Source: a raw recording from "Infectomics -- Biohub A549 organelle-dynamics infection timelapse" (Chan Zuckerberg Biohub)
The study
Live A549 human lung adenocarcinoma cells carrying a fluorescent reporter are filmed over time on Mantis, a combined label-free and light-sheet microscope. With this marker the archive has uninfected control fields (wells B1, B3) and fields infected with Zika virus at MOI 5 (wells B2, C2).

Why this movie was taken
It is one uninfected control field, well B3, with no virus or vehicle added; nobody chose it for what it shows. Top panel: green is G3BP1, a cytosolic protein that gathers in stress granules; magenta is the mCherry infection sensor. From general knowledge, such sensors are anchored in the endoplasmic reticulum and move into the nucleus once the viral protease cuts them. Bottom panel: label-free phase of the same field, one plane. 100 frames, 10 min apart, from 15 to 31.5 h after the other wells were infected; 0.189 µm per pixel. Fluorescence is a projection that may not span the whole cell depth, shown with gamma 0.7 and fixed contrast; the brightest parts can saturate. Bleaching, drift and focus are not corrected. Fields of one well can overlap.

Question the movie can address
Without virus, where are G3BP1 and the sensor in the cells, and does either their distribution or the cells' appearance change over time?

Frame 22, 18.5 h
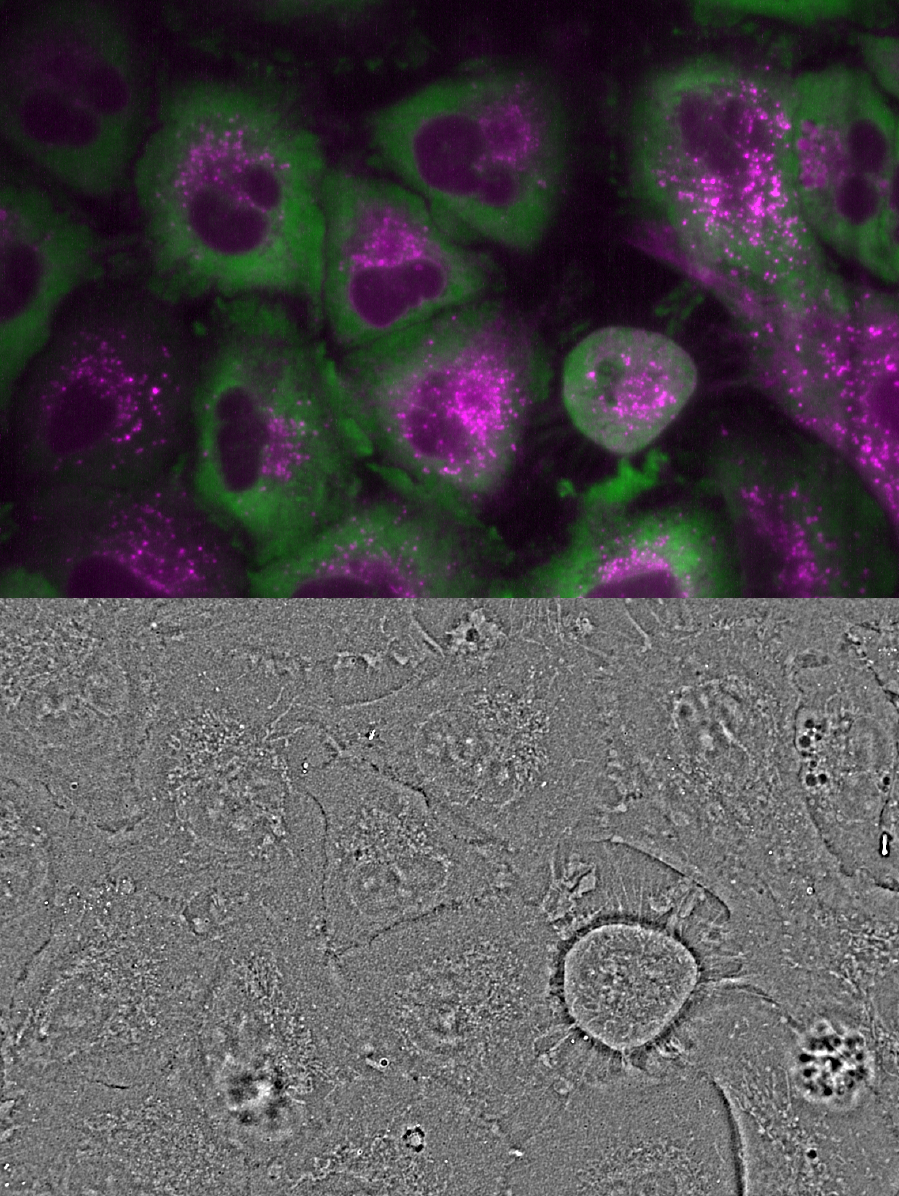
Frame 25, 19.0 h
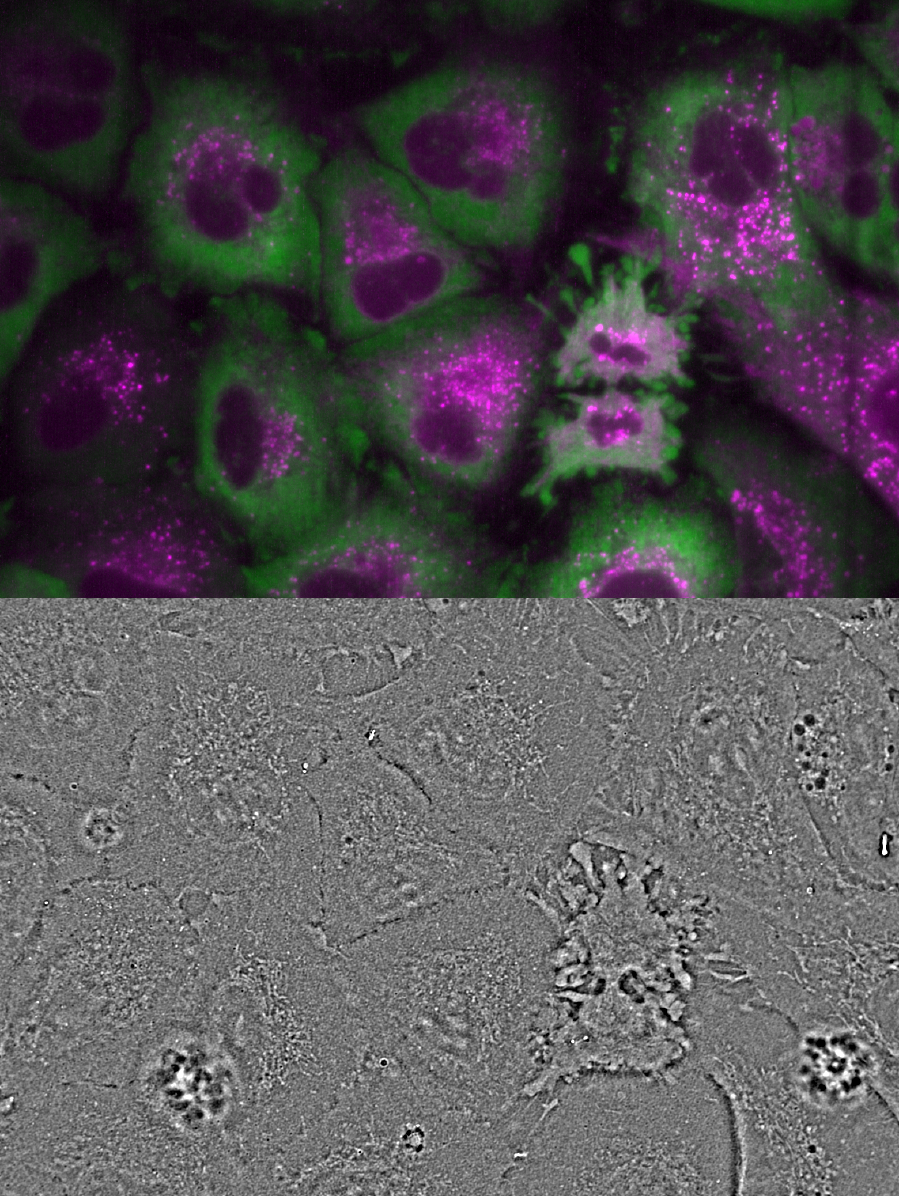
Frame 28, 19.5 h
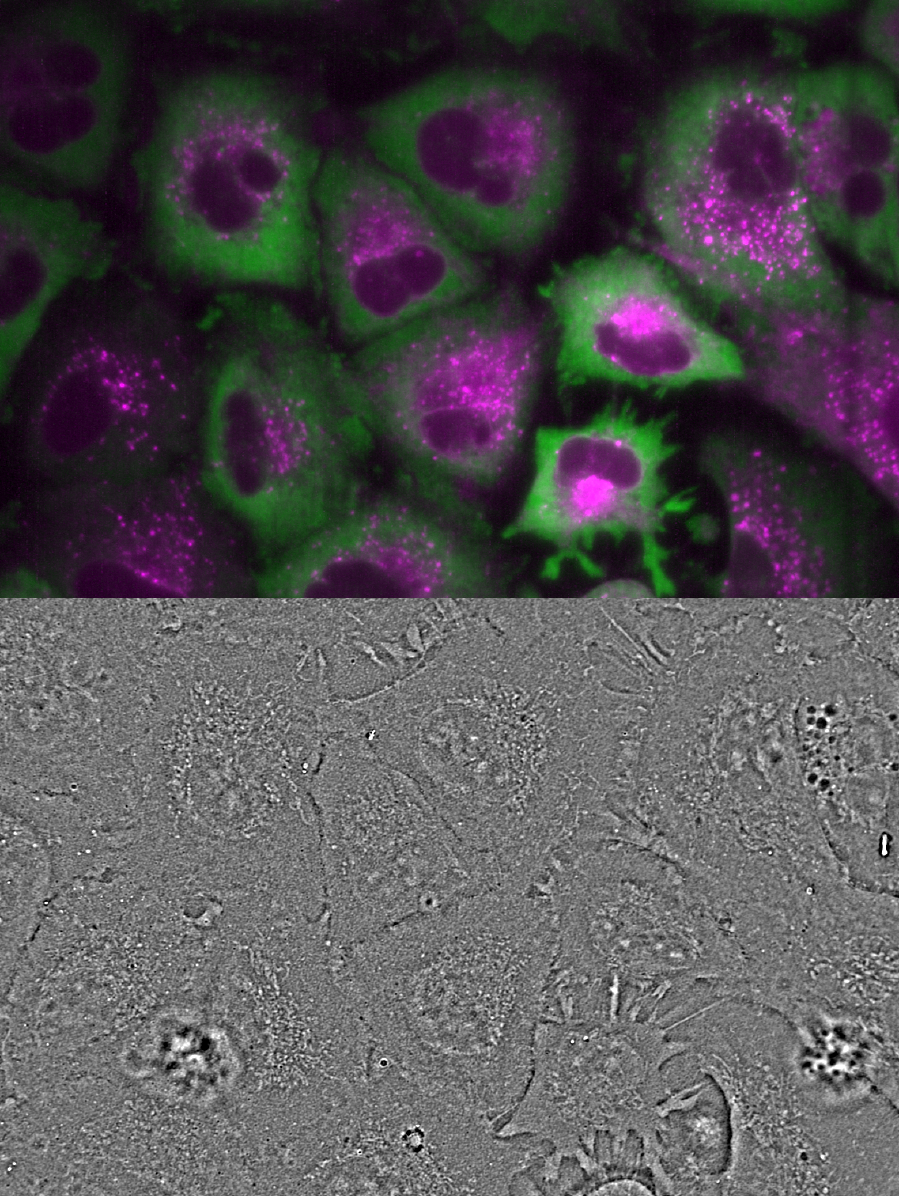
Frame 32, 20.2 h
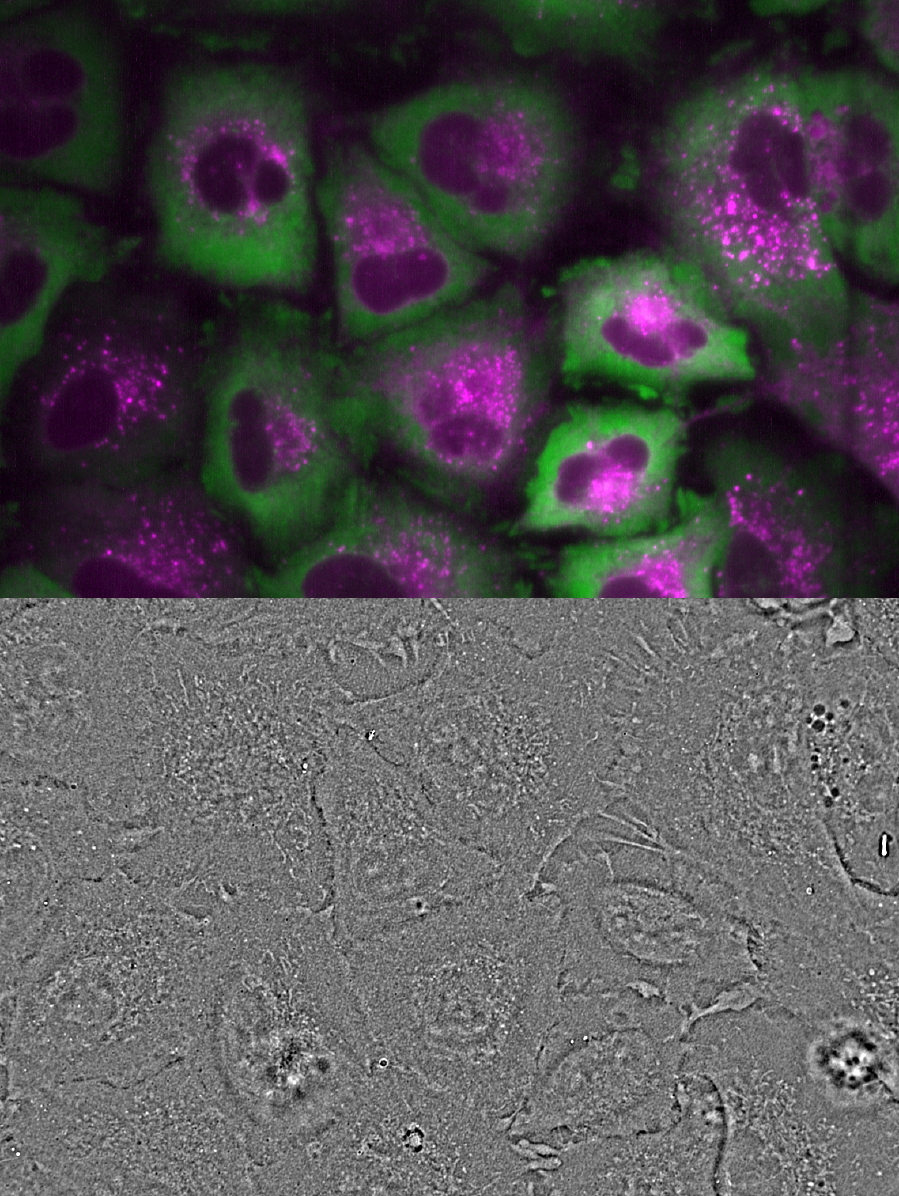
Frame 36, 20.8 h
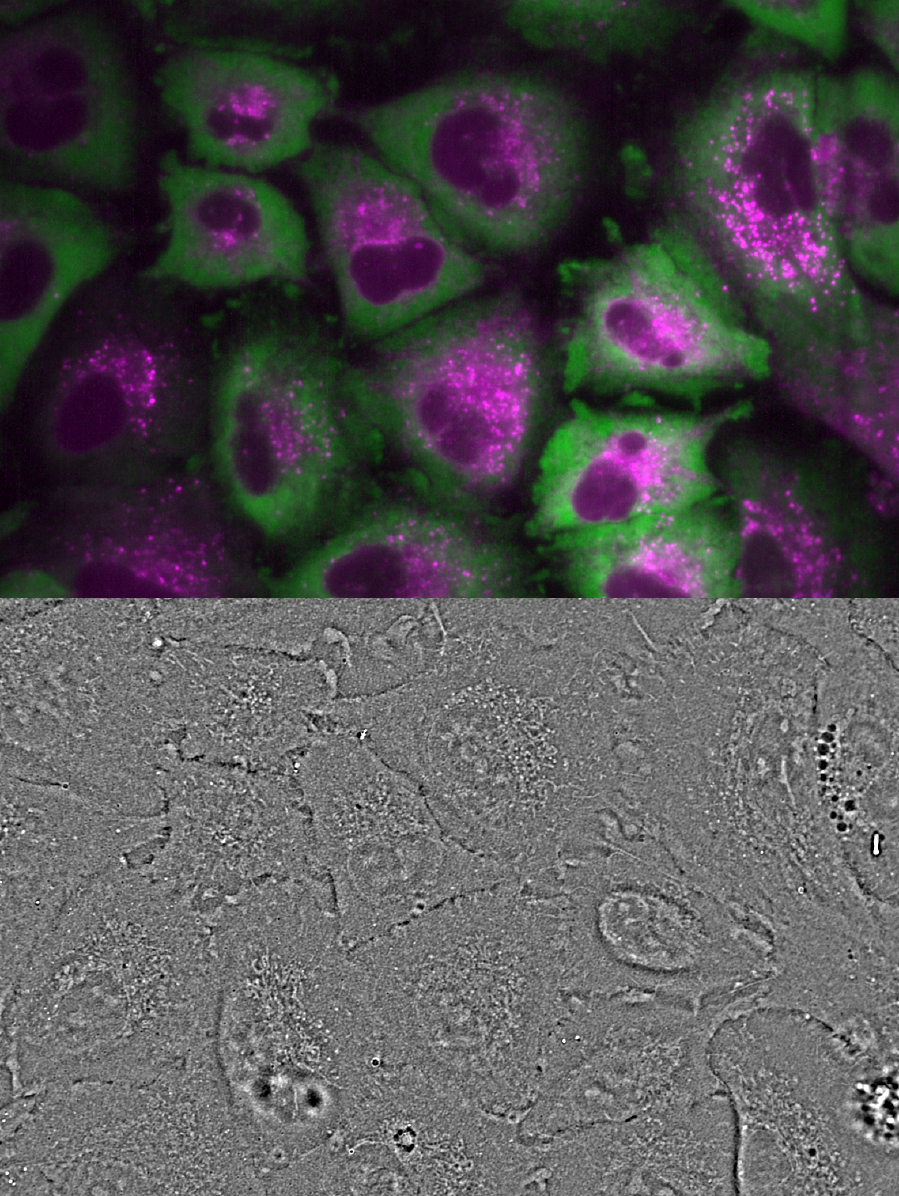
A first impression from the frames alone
Neighbours push into the space a mitotic cell vacates, and this may set their later shape. Seen: as the lower neighbour rounds near 19.3-19.5 h, the first lower daughter extends long, bulb-tipped fingers into the vacated ground. As the G3BP1-dim cell rounds at 23.0 h, the first upper daughter, smooth on that side at 22.5 h, grows spiky protrusions toward it and by 24.2 h has become a tall cone pointing there. When the puncta-rich cell rounds at 29.0-29.5 h, the same daughter extends a foot along that side, then apical fingers by 30.0 h. Known: losing contact can release local inhibition of protrusion. Inference: each division may briefly steer nearby cells and leave a lasting axis. The notes treat these changes as unrelated.

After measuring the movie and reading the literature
Some neighbours reach toward a rounded dividing cell
When a cultured lung cancer cell rounds up to divide, the edges facing the space it leaves creep about 0.2 micrometres in ten minutes in most of the 16 divisions measured, and in about a third a neighbour clearly points a finger at it, but there is no sign that this sets the neighbour's later shape.

The tests that would settle the claim cannot be run here: whether protrusion precedes junction release needs faster imaging and actin or membrane labels, and cause needs a perturbation. The test for a lasting effect could be made on one cell and came out against it. The upper daughter's cone points about 35° away from the rounded cell, into a strip that was empty before the division, and much of its growth follows the daughters' re-spreading while another cell pushes in.

The short-lived part is partly right. Of the three examples, one is clear: as the dim cell rounds, the daughter next to it grows fingers about 7-8 µm long that touch it by frame 50, although single-frame protrusions of nearly equal area occurred earlier without rounding there. The lower daughter had just divided and was spiky on all sides. Beside the puncta-rich cell only a corner foot and apical spikes appear while the long facing edge stays straight.

Across 16 hand-chosen roundings in five control fields, gap edges moved inward by a median of 0.20 µm in one 10-min step, in 15 of 16 events, or 13 of 16 when thin structures were closed out; 531 random windows matched for gap area and width gave 0.02. The earlier same-place comparison agreed, 12-14 of 16 positive. The size is about one pixel, 23% of random windows exceed it, the clear finger event itself gave only +0.02 with this mask, and one field gave nothing. Clear fingers toward the round cell were seen in 5 of 16, ambiguous in 5, none in 6, scored unblinded. A hole in one field did not close over 16 h, so open space alone is not enough.

Could the imaging make this? The fluorescence is a projection of unknown depth: a cell that becomes tall could uncover edges that had lain beneath its skirts, and glow or swelling could count as filling. Masks and local registration limit this but do not exclude it. The 10-min sampling hides the order of events; gamma and fixed contrast affect thresholds.

Mechanism is open. Phase shows fibres linking round cells to finger-bearing edges in two sequences, and mitotic cells strengthen adhesion to neighbours and tension their junctions (citing other work), so fingers may be drawn out. Active crawling toward a departing cell is known for apoptotic extrusion (the nearest paper opened). What remains new is only that a small, variable version accompanies mitosis in these fields. The record has no paper, and my searches cover open titles and abstracts only.

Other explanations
(a) Passive drawing out by still-attached junctions or retraction fibres. For: fingers at f49-50 point to and touch the round cell; phase fibres; mitotic cells strengthen cell-cell adhesion and tension neighbours' junctions (citing other work). Against: shift survives removal of thin structures. About 40% as main cause.
(b) Active protrusion freed by loss of contact. For: known crawling toward extruding cells; advance above matched windows. Against: straight edge at f86-88, no clear fingers in 11 of 16 (6 none, 5 ambiguous), a 16-h hole with no net closure. About 35%.
(c) Measurement bias: about one pixel, integer registration, hand-picked events, swelling of the mitotic cell beyond its mask, light and projection changes when a tall cell forms. About 25% that this explains most of the population shift.
(d) Autonomous post-mitotic re-spreading for the lower daughter: about 65% for that case.
(e) Cone from growth into the old slot plus crowding by re-spreading daughters, the puncta-rich cell and an incoming magenta cell: about 75% for the cone.

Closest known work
Nearest opened: PMC7810754 (passages): MDCK neighbours extend basal lamellipodia toward an apoptotic extruding cell, lasting longer than spontaneous fluctuations. Same: neighbours reach toward a leaving cell. Differs: death, permanent closure, actin shown. Left as new: only that a small, variable version accompanies mitotic rounding in these fields.
PMC11744050 (passages): MDCK mitotic rounding and neighbour junctions; cites Monster et al. 2021 (not opened) for raised tension and vinculin on the neighbour's side. Differs: junction leak, no protrusion or later shape.
PMC10104879 (passages): mitotic HeLa cells strengthen adhesion to adjacent cells; supports tethering; force spectroscopy.
PMC7614879 (passages): daughters re-spread along retraction fibres into the mother's footprint; about the dividing cell.
PMC4268690 (passages): division stirs neighbouring endothelial cells; flow, not fingers.
PMC10173786 (abstract only): lamellipodia-like protrusions at ordinary epithelial junctions.

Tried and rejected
First segmentation of the upper daughter (threshold 42) merged it with other cells; its areas and axes discarded. Protrusion index after f53 discarded because adjacent cell edges entered; over that contaminated whole series f49-51 rank only 7th, 12th and 11th of 51. Automatic apex positions from f55 ran into the neighbour. Step 86 to 87 (-0.58) excluded from the 16 because the cell was still shrinking. The 17-event version (15 of 17 positive, p = 0.02, paired higher in 14 of 17) contained two steps of one mitosis. Same-place baselines had narrower clefts, hence the matched random control. Random windows may include roundings I did not list. Edge-velocity by angle for each neighbour was not done; cells could not be segmented individually.

